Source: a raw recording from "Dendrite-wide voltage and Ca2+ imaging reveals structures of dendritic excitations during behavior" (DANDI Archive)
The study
Neurons in mouse hippocampal CA2 carry an AAV-delivered pair of indicators, Voltron2 (loaded with JF608 dye) for voltage and GCaMP8m for calcium. They are viewed from the side through an implanted prism with a spinning-disk one-photon microscope during behaviour, to ask how electrical and calcium signals are organised across the dendrites.

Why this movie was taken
It is one of several recordings, from different mice, and was not selected for its content; it may be uneventful. Male C57BL/6J, 99 days. Only GCaMP8m is shown (brighter as calcium rises), not the 1 kHz voltage channel. Top: fluorescence, fixed contrast. Bottom: same field, dF/F against each pixel's 30th percentile in this clip, -1% (black) to +17% (white), with slow fading divided out. Leftover brain motion can briefly outline edges and specks there. The clip runs 0 to 57.52 s in 200 frames, about 0.29 s apart, each averaging 12 raw frames (about 41.5 Hz), so faster events are blurred. Rigid motion correction was applied. No scale, behaviour or reward times are available; the picture may be rotated or mirrored.

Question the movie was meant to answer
Does calcium change in the labelled dendrites during this stretch of behaviour, and if so where, when and how widely?

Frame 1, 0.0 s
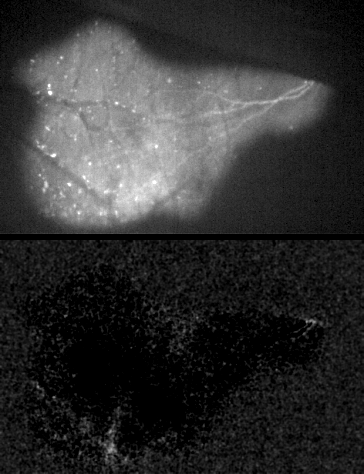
CA2 pyramidal neurons collect input on branching dendrites, where synaptic current, local dendritic spikes and action potentials travelling back from the soma can all open voltage-gated calcium channels, while NMDA receptors add calcium at active synapses. GCaMP8m binds that calcium and brightens, so it reports the slower consequence of electrical activity rather than voltage itself. The experiment asks whether calcium rises in single branches, in a whole arbor, or across many cells together.

Here two or three thin dendrites are resolved, converging toward one tip of the tissue and probably belonging to one or a few neurons; no soma is clear. The surrounding haze is probably out-of-focus labelled neuropil, so changes there would sum many processes. Dark branching tracks are probably blood vessels, which absorb light, and the scattered bright puncta could be indicator aggregates or autofluorescent granules.

The neuropil starts dim: about two thirds of the tissue lies at or below its low-percentile baseline, deepest in a central core beside a looping vessel. That alone does not show low calcium. Little asynchronous activity, more light absorbed by blood, or imperfect fading correction would look alike. A faint streak beside a vessel-like track at the lower border and a weak central patch sit slightly higher. The thin paired outlines on the converging dendrites look more like residual motion than dendritic calcium entry.

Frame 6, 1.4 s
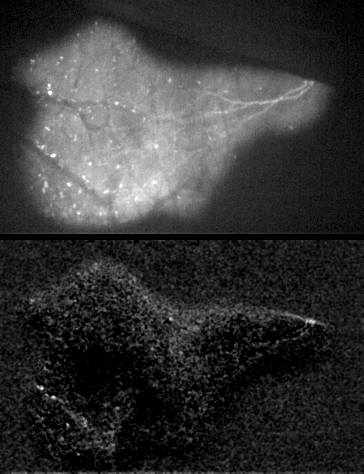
The dendrites show no calcium transient over this second and a half. If back-propagating spikes or a dendritic spike had loaded a branch, GCaMP8m should brighten along its shaft, but the converging dendrites change only at the tissue tip and along thin outlines, while their trunks stay near baseline.

The tissue itself probably shifts slightly. A faint rim builds along its upper border from about 0.3 s, together with brighter specks and a line along the lower-left vessel; this edge-bound pattern fits displacement better than synaptic drive confined to a border. The neuropil also brightens gradually, by about 2% almost everywhere. The central core rises by a similar amount but began several percent lower, so it still looks low. A small asynchronous calcium rise summed over many out-of-focus processes could do this, and so could a fall in blood volume, a focus change or imperfect fading correction.

The streak beside the lower vessel fades as the nearby vessel edge brightens, so movement or a change in vessel diameter now seems likelier there than local neuropil calcium.

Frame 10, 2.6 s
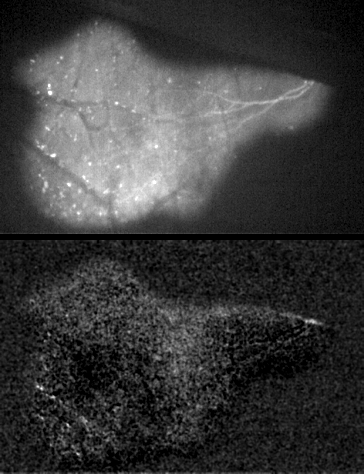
The diffuse CA2 neuropil signal keeps rising, by about 2% in just over a second, while the resolved dendrites still show no calcium transient. The patch in the central tissue persists from 1.7 s and extends downward, the upper lobe fills in, and the low core, which climbs slightly faster than its surroundings, shrinks by 2.6 s. So gradual and broad a rise would fit weak, asynchronous calcium entry summed over many out-of-focus processes better than one synchronous burst, which GCaMP8m should report with a sharp onset.

A fall in blood volume, letting more light through, is a serious alternative, and it could also explain why some places change more than others. A large focus change is less likely, because vessel tracks and dendritic branches keep nearly the same contrast against their surroundings, but a small depth shift remains possible.

The converging dendrites stay near baseline apart from thin outlines. The rim along the upper border shifts sides at 1.7 s and then weakens, while the tip and lower-left vessel edge vary from moment to moment, supporting residual motion there.

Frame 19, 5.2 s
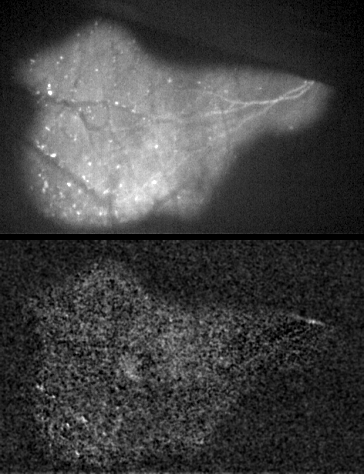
A compact patch brightens within what had been the low core of the neuropil: faint by 3.5 s, clear at 4.0–4.3 s, and still present, somewhat broader, at 5.2 s. A small group of processes, or one out-of-focus cell, may be taking up calcium here, with the gradual onset and persistence suggesting repeated or asynchronous activity rather than one brief spike.

A vessel is at least as plausible. This spot was about 2% darker than its neighbours in the first 1.4 s and is now about 1.4% brighter, so it swings through its surroundings rather than rising from a shared level. It also lies on a diffuse dark band in the raw fluorescence, as an absorbing vessel outside the focal plane would cast. The patch holds its place while the tissue borders flicker, so lateral motion explains it poorly.

Around it, the low core fills toward the level of its surroundings while the older central patch softens by 5.2 s. The diffuse signal is therefore becoming more even rather than surging, which fits slow blood-volume or focus drift at least as well as population calcium entry.

The converging dendrites still show no shaft-wide transient. The dark lower border comes and goes between frames, marking continued tissue movement.

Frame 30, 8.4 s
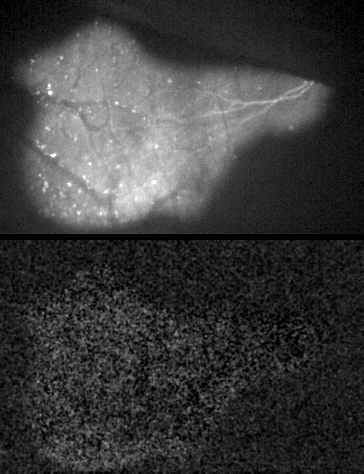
The compact central patch ends, sinking from just above its surroundings to slightly below them. It is smaller but still distinct at 5.8 s, nearly gone by 6.4 s, and about 1% darker than neighbouring neuropil from 6.9 s. If a few processes had been admitting calcium, their pumps and exchangers would clear it at this pace, and GCaMP8m unbinds fast enough to follow. Clearance alone would return the spot to its starting level, though, and that level was itself darker than the surroundings, so a vessel shadow deepening again fits equally well. Movement peaks at 6.4 s, when the tissue tip and lower-left vessel edge light up, but the patch does not return once those outlines subside at 6.9 s, so motion did not merely hide it.

The surrounding neuropil becomes more even, then dims by 8.4 s, most clearly in its central and upper parts. This slow fall without a preceding sharp rise fits blood-volume or focus drift as well as fading asynchronous activity. A band along the lower border at 7.8 s, while the tip stays low, probably reflects a shift in tissue position.

The converging dendrites show no shaft-wide calcium transient.

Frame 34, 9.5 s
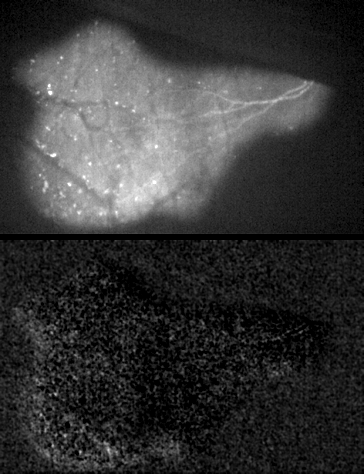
The CA2 neuropil continues its decline, with no sign of a new calcium burst. It loses a little over 2% between 8.4 and 9.5 s, at much the same rate in the core as around it. The core only looks dark first because it was already slightly lower. Clearance of calcium after weak asynchronous activity could contribute, but so even a fall suggests something shared by the whole tissue, such as more blood absorbing light.

The tissue also shifts. The upper border darkens as the opposite lower-left margin and its puncta brighten, as expected if it moves that way. The looping vessel in the upper part of the tissue becomes very slightly darker against its surroundings, which would fit more absorbing blood or a small depth change, though the difference is close to the noise.

Thin lines appear along the converging dendrites near the tip from 8.7 s and persist. They follow edges while the surrounding tissue dims, and they coincide with this shift, so displacement is likelier than a dendritic calcium transient, though weak calcium entry cannot be excluded.

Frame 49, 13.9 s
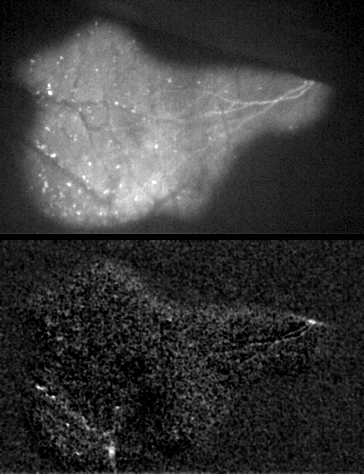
The CA2 neuropil passes through a slow trough and begins to recover, with no calcium burst. By 11.6 s it has lost about 7% of its brightness since 5 s, and the low signal covers nearly all the tissue. It then lifts from the outer parts inward. What stays low at 13.0–13.9 s is a slanting band together with a patch beside the looping vessel. The band falls about 12%, nearly twice as much as the tissue as a whole, and the compact patch of 4–5 s lay at its upper end.

A long structure that swings both above and below its surroundings, along a track already dark in the raw fluorescence, fits an out-of-focus vessel changing in blood content better than a dendrite changing in calcium. Calcium-insensitive GFP in mouse cortex shows such vessel-shaped brightness changes too (PMC12119086). Reduced asynchronous calcium entry or a depth shift could still contribute. The core stays dark at 12.4 s although the border bands have weakened, so sideways displacement explains it poorly.

At 13.9 s the tissue appears to jump back: the lower-left border gives way to a bright upper border, while the vessel edge and tissue tip flare. The dendrites show dark and bright lines side by side, marking displacement rather than calcium filling their shafts.

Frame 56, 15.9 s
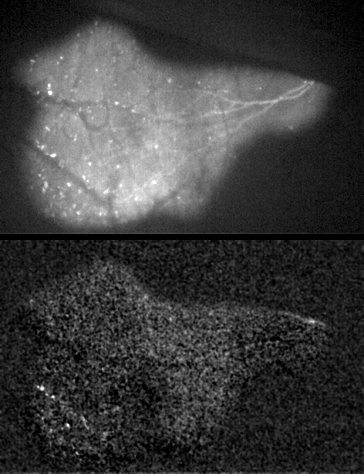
The CA2 neuropil keeps recovering slowly from its trough, and the recovery is lopsided. The tissue between the central core and the converging dendrites rises first, is distinct by about 15.0 s, and then extends into the upper lobe by 15.9 s. The core lags but is partly filled in by the end. This refines my outer-to-inner description at 13.9 s: one side leads.

The rise is only a few percent over about two seconds, without the sharp onset expected from synchronous spiking. Returning asynchronous calcium entry into many out-of-focus processes could produce it, but so could blood volume falling or the tissue tilting slightly in depth, which would affect one side before the other.

The paired lines along the dendrites persist at 14.2 s and are largely gone by 15.0 s, while a bright rim remains along the tip's upper edge. The dendrites therefore settle from displacement, with no shaft-wide calcium transient; the tissue around them near the tip stays low even as the neighbouring neuropil rises.

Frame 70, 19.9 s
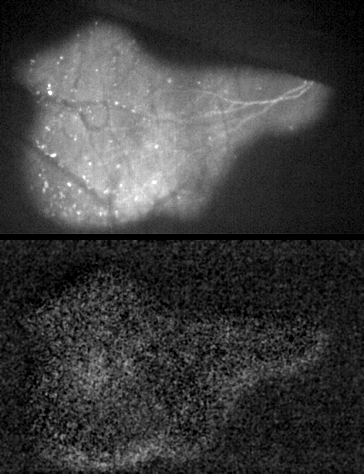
Two small patches of central CA2 neuropil beside the looping vessel become slightly brighter than their surroundings, while the wider tissue levels off and then partly dims. They emerge faintly around 17.3 s. The one nearer the converging dendrites is compact at 18.5 s, nearly 2% above its neighbours, and softens by 19.9 s, while the other stays broad and is raised by only about half a percent. They persist through border displacement at 18.5 s and its easing at 19.4 s, so sideways motion alone explains them poorly.

Asynchronous calcium entry into a few processes or out-of-focus cells could do this. However, both patches lie where the neuropil was lowest in the 11–13 s trough, the compact one at the upper end of the slanting dark band. The same places thus swing from deficit to excess, which fits a vessel whose blood content falls at least as well. The vessels and the dendrites' finer branches keep their contrast, giving no support to a focus change.

The side that led the recovery stays elevated through about 17.9 s, then dims by 19.9 s. That slow exchange resembles a vascular change or tissue tilt at least as much as spreading activity.

The dendrites show no shaft-wide calcium transient. Bright lower and dark upper borders mark another shift.

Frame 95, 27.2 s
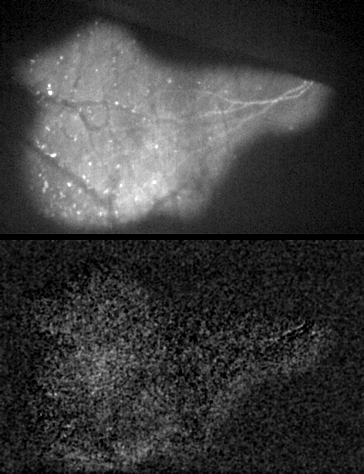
The central CA2 neuropil beside the looping vessel waxes and wanes over seconds, mostly together with the tissue around it and without a synchronous calcium burst. Its patch is broad at 21.1 s, tighter at 22.3 s, weaker by 23.7 s, lost in a general dimming at 26.0 s and clear again at 27.2 s. Its excess over neighbouring neuropil stays within about half a percent. Recurrent asynchronous activity in a few out-of-focus processes could do this, but so small and shared a change favours a tissue-wide cause. At 27.2 s the patch returns alongside the same bright lower border and dark upper border as at 19.9 s, so tissue position may contribute more than I suggested then. It is not the whole explanation, because the patch is also present at 22.3 s with the tip's rim bright.

The whole tissue loses about 2% between 25 and 26.3 s, most in an irregular area between this patch and the dendrites, then recovers within about a second. Such a brief, patchy loss looks more like blood absorption or a depth shift than calcium clearance, since no distinct calcium rise precedes it there.

The dendrites show no shaft-wide transient; their paired lines at 27.2 s mark displacement.

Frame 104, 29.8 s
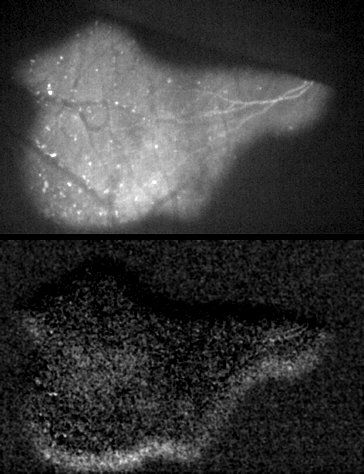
The central CA2 neuropil beside the looping vessel goes through another slow swell and partial fade. Its patch strengthens and broadens by 27.7-28.0 s, resolves into two neighbouring parts around 28.9 s, much like the pair seen near 18 s, then weakens by 29.8 s. Recurring activity in the same few out-of-focus processes or cells could load calcium there repeatedly, without the sharp onset expected from a synchronous burst.

The whole tissue is displaced most at 29.8 s, when the upper border goes dark and the lower border brightens strongly, yet the patch is weaker then than at 28.9 s. Sideways position therefore drives it less than I allowed at 27.2 s, although depth and blood volume remain open. The upper lobe rises with the patch, then dims from 28.3 s before the largest shift, suggesting a broader optical or vascular drift.

Tissue around the dendrites near the tip brightens diffusely at 29.5 s, just before the border band, probably from movement. The dendrites carry only paired lines, with no shaft-wide transient.

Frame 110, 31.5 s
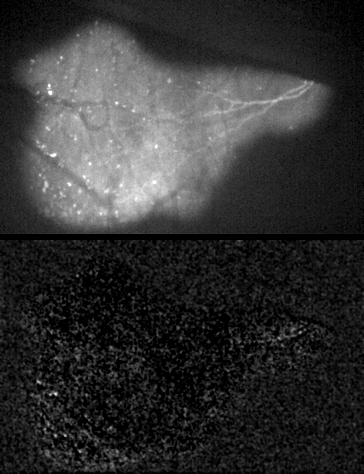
The CA2 neuropil sinks into another broad low phase, and the central patch beside the looping vessel fades with it. The borders relax sharply between 29.8 and 30.1 s, yet the patch survives that jump and weakens only gradually, leaving a faint remnant by 31.5 s. This supports the view that sideways position does not drive it. GCaMP8m alone should fall faster after calcium entry stops, so a decline over more than a second would mean activity tapering off across several processes, or a slow blood-volume or depth change. The upper lobe and the tissue toward the dendrites dim too, as in the earlier trough, which favours a shared optical or vascular cause for at least part of it.

Near the tip, a thin bright line stays along the dendrites after the large displacement has eased, while the glow beside them fades. Weak local calcium is possible, but the line is narrow and steady, does not spread down the trunks, and still has a dark edge beside it at 31.5 s, so residual misalignment or sharper focus remains likelier.

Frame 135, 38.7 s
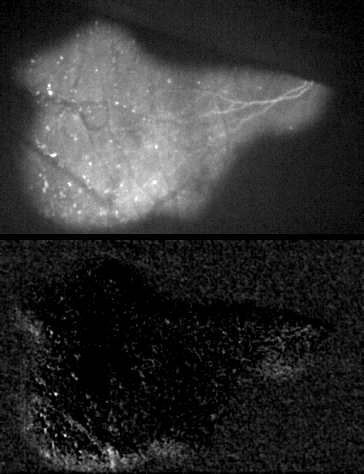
One neuron, or a tightly synchronised few, loads its whole visible arbor with calcium: the first unambiguous dendritic transient. Near baseline at 35.0 s, both converging trunks and their branches fill together at 35.3 s. The shafts brighten by about 30% on average, nearer 37% toward the tip and 20% at the far ends. Under a fifth of that remains at 35.6 s and about 1% at 35.8 s. Shared activation makes a common parent cell likelier, probably with its soma or main trunk near the tip; CA2 cells typically send out one apical dendrite that soon splits into several branches (PMC4270080).

So broad and brief a signal fits a short spike burst or complex spike back-propagating from the soma and opening voltage-gated calcium channels. A plateau lasting many hundreds of milliseconds is unlikely, because GCaMP8m falls within a frame or two. Isolated synaptic input to one branch fits poorly. Weaker far ends could mean weaker invasion or defocus; the sampling cannot show where it began.

The neuropil away from these dendrites does not brighten with them, so this is not a population burst. The earlier thin lines look unlike this filled-shaft signal, supporting displacement. By 38.7 s the neuropil darkens further, most in the patch beside the looping vessel, while the lower-left margin brightens and the upper border darkens, so movement probably contributes again.

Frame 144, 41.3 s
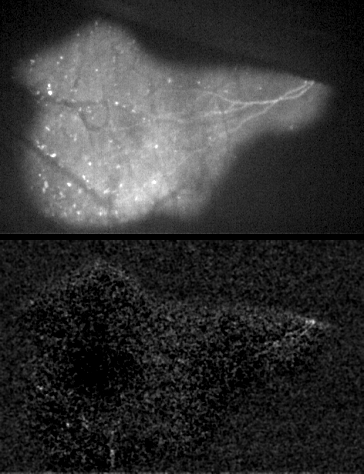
The CA2 neuropil reaches the bottom of its second broad trough and starts to recover, with no calcium burst. Nearly all the tissue stays low through 40.5 s, and the patch beside the looping vessel is about 4% below its surroundings. The tissue then lifts from the outer parts and the dendrite side by 41.0-41.3 s, while this core lags. The order resembles the 11 s trough, when no arbor-wide transient had come before, so the dendritic event at 35.3 s is unlikely to have caused this one. There, however, the slanting band was the deepest part; here the patch is.

The tissue jumps sideways between 39.9 and 40.5 s, swapping a bright lower-left border for a bright upper one. The neuropil begins to brighten only after that jump and climbs gradually. A focus change carried by the jump should act at once, so a slower process set in motion around then, such as falling blood volume or returning asynchronous activity, fits better. The vessel branch at the lower border stays bright after neighbouring edges fade, so its diameter or position may have changed.

The dendrites brighten only as thin lines near the tip, arriving with the shift; their trunks do not fill, so displacement is likelier than a second transient.

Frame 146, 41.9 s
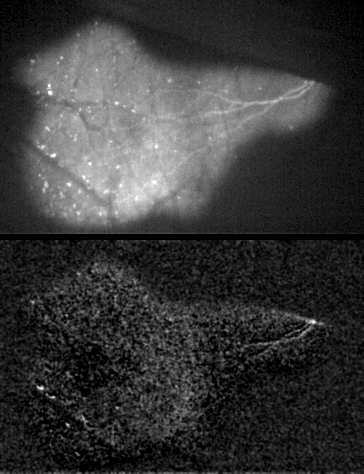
The CA2 neuropil speeds up its recovery from the trough, and the side toward the dendrites leads again, as it did near 15 s. That region lifts weakly at 41.6 s and clearly by 41.9 s; the upper lobe follows, while the low core shrinks but persists. The tissue as a whole gains nearly 2% in 0.6 s. Falling blood volume would let more light through gradually like this, and returning asynchronous calcium entry could add to it. The looping vessel and the dendrites' finer branches keep their contrast over the same interval, so there is no sign of a focus change large enough to drive the recovery, though a slight tilt cannot be excluded.

The dendrites gain sharper bright lines near the tip, but dark lines lie alongside them and the lower-left vessel edge flares too, marking displacement rather than a second arbor-wide transient. The vessel branch at the lower border loses its brightness by 41.6 s, so a brief shift in its position now seems likelier than a lasting diameter change.

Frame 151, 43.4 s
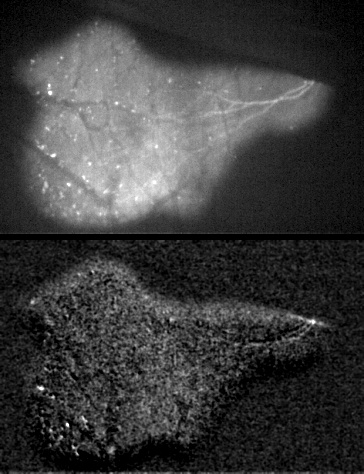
The CA2 neuropil completes most of its recovery as the low central core finally fills in, with no calcium burst. The core is still distinctly low at 42.2 s, shrinks through 42.8 s and is nearly level with its surroundings by 43.4 s, while the side toward the dendrites, which led, changes little. Recovery again ends at the core, as after the 11 s trough, and takes a similar few seconds. That repeatable order suggests a recurring tissue-wide process, such as blood volume falling or tilt reversing, although returning asynchronous calcium entry could add to it.

The looping vessel and the dendritic branches show no clear change in sharpness, so depth movement finds little support here. Sideways displacement does grow, with a brighter upper border and darker lower one, and the lower-border vessel branch brightens again from 42.8 s, supporting position rather than dilation there.

The dendrites keep only thin paired lines near the tip; their shafts do not fill, so the 35.3 s transient has not recurred here.

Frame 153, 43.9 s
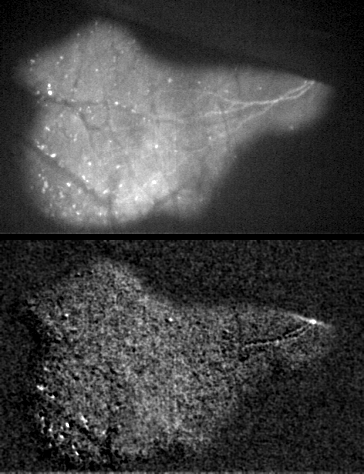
The CA2 neuropil continues its slow rise past the filled core, gaining about 2% in half a second across the central tissue and toward the dendrites, with no calcium burst. The rise is somewhat larger, about 3%, along the slanting band that was deepest in the 11–13 s trough, and weaker toward the lower left. Asynchronous calcium entry into many out-of-focus processes could contribute, but blood volume still falling would brighten the tissue broadly and an absorbing vessel track most of all. The looping vessel keeps its shape and nearly its contrast, so there is no clear sign of depth movement.

The tissue's displacement also changes direction. The upper rim and dark lower border ease by 43.6 s, then the margin opposite the tip darkens by 43.9 s. Part of the brightening near the lower border and beneath the dendrites is therefore recovery from that shift.

The dendrites now carry a prominent dark line beside a thin bright one, with the tip still bright. Their shafts do not fill, so displacement remains likelier than calcium entry.

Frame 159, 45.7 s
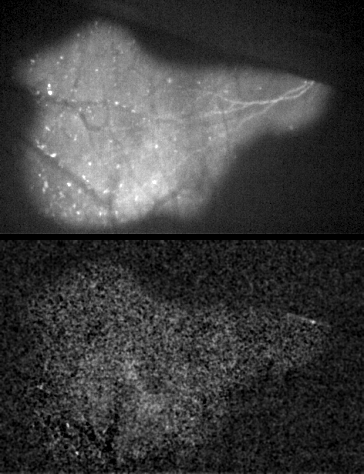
The slanting band in the central CA2 neuropil turns into a bright streak. A faint pair of patches at 44.5 s joins by 44.8 s, the streak is clearest at 45.1–45.4 s, nearly 3% above its surroundings, and it weakens but remains at 45.7 s. It forms after the border displacement has largely eased and keeps its place, so sideways motion explains it poorly. An out-of-focus dendrite or small bundle firing repeatedly could take up calcium here.

The streak has the same footprint as the low band of the 11–13 s trough, and it follows a track that is dark in the raw fluorescence along much of its length. A structure that is now brighter and was then darker than its surroundings fits an out-of-focus vessel losing blood volume more simply than a dendrite. Its shape also suggests that the compact patches near 4, 18 and 29 s lay at the upper end of this one structure. The looping vessel beside it does not visibly change, so a depth shift finds little support.

The surrounding neuropil dims by about 1%, especially in the upper lobe, so the streak stands out partly because its neighbours fall first.

The converging dendrites lose their paired lines without filling, consistent with displacement relaxing.

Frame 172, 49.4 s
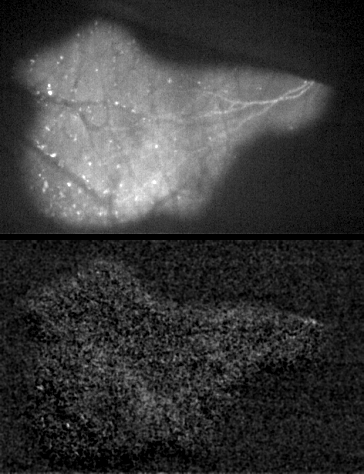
The slanting structure in the central CA2 neuropil stays slightly brighter than its surroundings for several seconds, by 1–2% at first. Its two ends remain raised at 46.2 and 46.8 s, a narrow streak links them again at 47.4-48.3 s, and only a diffuse remnant, about half a percent, is left by 49.4 s. Repeated or asynchronous calcium entry into an out-of-focus dendrite or bundle could sustain this, since GCaMP8m alone would fall within a fraction of a second after entry stopped. But so slow a decline, following the same track that was dark in the earlier trough, fits a vessel gradually refilling with blood at least as well.

The tissue lurches at 47.4 s, when the lower border and the underside of the tip brighten. The streak outlasts that shift, so sideways motion does not create it. By 49.4 s the surrounding neuropil also dims broadly, perhaps entering another low phase, while the upper border brightens and the lower one darkens.

The converging dendrites show no shaft-wide transient, only a bright edge at the tip.

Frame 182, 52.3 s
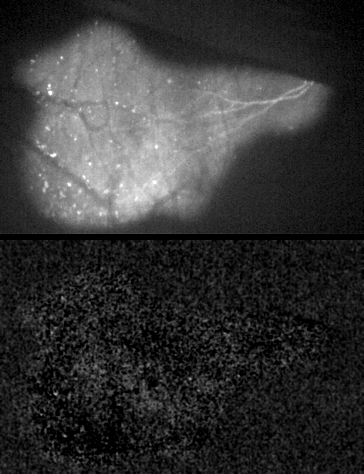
The CA2 neuropil briefly lifts, then falls into a low phase, with no calcium burst. The low phase I suspected at 49.4 s was therefore interrupted: the tissue brightens weakly and fairly evenly through 50.9-51.5 s, then loses about 1% within a second, most clearly in the upper lobe, the tissue toward the dendrites and the lower-left region. The fall accompanies a shift of the tissue from 51.5 s, so movement probably contributes directly this time; rising blood volume or waning asynchronous calcium entry could add to it. The looping vessel keeps its form, so a change in depth is not evident.

The slanting central structure was not finished at 49.4 s. One end is a compact patch at 50.0 s, the streak is visible again at 50.3 s, and weak remnants outlast the surrounding dimming at 52.3 s, all within about 1% of their surroundings. Low, repeated activity in a few processes remains possible, but the structure's earlier swing from dark to bright favours a vessel.

The converging dendrites show no shaft-wide transient; the bright edge at their tip disappears after 51.5 s as the tissue shifts back.

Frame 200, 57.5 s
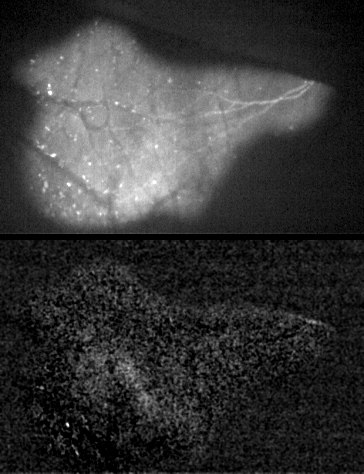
The slanting structure in the central CA2 neuropil brightens again. A broad patch and a separate smaller one brighten by 53.2-54.1 s, soften at 55.8 s, and give way to a clear narrow streak at 57.5 s, nearly 3% above its surroundings. A few out-of-focus processes admitting calcium repeatedly could do this. However, this is the same track that was darker than its surroundings in the 11–13 s trough, and changing absorption in an out-of-focus vessel accounts for both signs. The looping vessel looks the same at 52.3 and 57.5 s and the dendrites' finer branches show no consistent loss of contrast, so depth change is not needed to explain the streak.

The neuropil toward the dendrites dips irregularly at 53.2 s and recovers by 54.1 s, as at 26 s, fitting transient blood absorption or defocus better than calcium clearance. The lower-left tissue stays low.

The dendrites show only a bright edge at the tip, probably displacement. Apart from the 35.3 s event, their shafts have stayed within about 1% of the local neuropil throughout the minute, so that event remains the only arbor-wide calcium transient, without a population burst.

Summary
CA2 pyramidal neurons admit calcium into their dendrites when synaptic input, dendritic spikes or back-propagating action potentials open calcium-permeable channels, and GCaMP8m reports that entry. For most of this minute the resolved dendrites, which probably belong to one or a few neurons, stayed within about 1% of the neuropil beside them. The exception came at 35.3 s, when both converging trunks and their branches filled together, brightening by about 30%. They were at baseline at 35.0 s, kept under a fifth of the rise at 35.6 s and were back within about 1% by 35.8 s. A short spike burst or complex spike invading the whole arbor is the likeliest cause.

The surrounding neuropil changed slowly by several percent, with troughs near 12 s and 40 s and no population burst. Blood volume and asynchronous calcium entry could each contribute; vessels and dendrites kept their contrast within a few percent, so a large focus change is unlikely. A slanting central band beside the looping vessel was darker than its surroundings at 0–1.4 s and 11–15 s and brighter near 4–5, 19, 45 and 57.5 s. It follows a dark track in the raw fluorescence, which fits an out-of-focus vessel better than a dendrite. Paired lines along the dendrites and bright or dark borders (29.8, 43.4 s) mark tissue displacement.

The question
Largely answered for the resolved dendrites. Calcium clearly changed in them once: the 35.3 s transient covered the full visible shafts of the converging branches, rose within about 0.3 s and was essentially over 0.6 s after its brightest frame, while distant neuropil did not rise with it. It was therefore wide within an arbor but not across the population. No transient confined to one resolved branch rose above the noise, although weak or brief ones could be lost in averaging. The central patches (4.0-5.2, 18.5, 45.1 and 57.5 s) are more likely vascular than calcium signals, but this is not established. Where the 35.3 s event began, how many cells took part, and its relation to voltage or behaviour cannot be told here.

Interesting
1. The arbor-wide event was isolated. It could mean that this neuron rarely fires bursts strong enough to load every visible branch; labelled arbors in three other mice of this dataset had several events in equally long clips, some lasting seconds. I am confident of the event but, from one example, not of its rarity. Aligning the 1 kHz voltage with raw calcium frames over longer recordings would show the spike pattern, origin and branch timing.

2. The slanting band reversed sign, falling about 12% when the tissue fell 7% and later standing nearly 3% above its surroundings. It could be an absorbing vessel outside the focal plane, as calcium-insensitive GFP shows in mouse cortex (PMC12119086), or a dendrite with recurrent activity. Confidence in the vessel is moderate; the in-focus vessels showed no consistent widening in the troughs. Refocusing there, adding a calcium-insensitive reference and checking voltage would separate these.

3. The slow neuropil swings followed small tissue deformations by roughly one to two seconds, and both troughs recovered with the dendrite side leading and the central core or slanting band last. A focus change should act at once, so this delay could reflect blood volume responding to movement or arousal, or slowly changing neuropil activity. The delay is moderately certain, the cause is not, and there are few cycles. Recording haemoglobin absorption, depth, running and pupil together would test it.

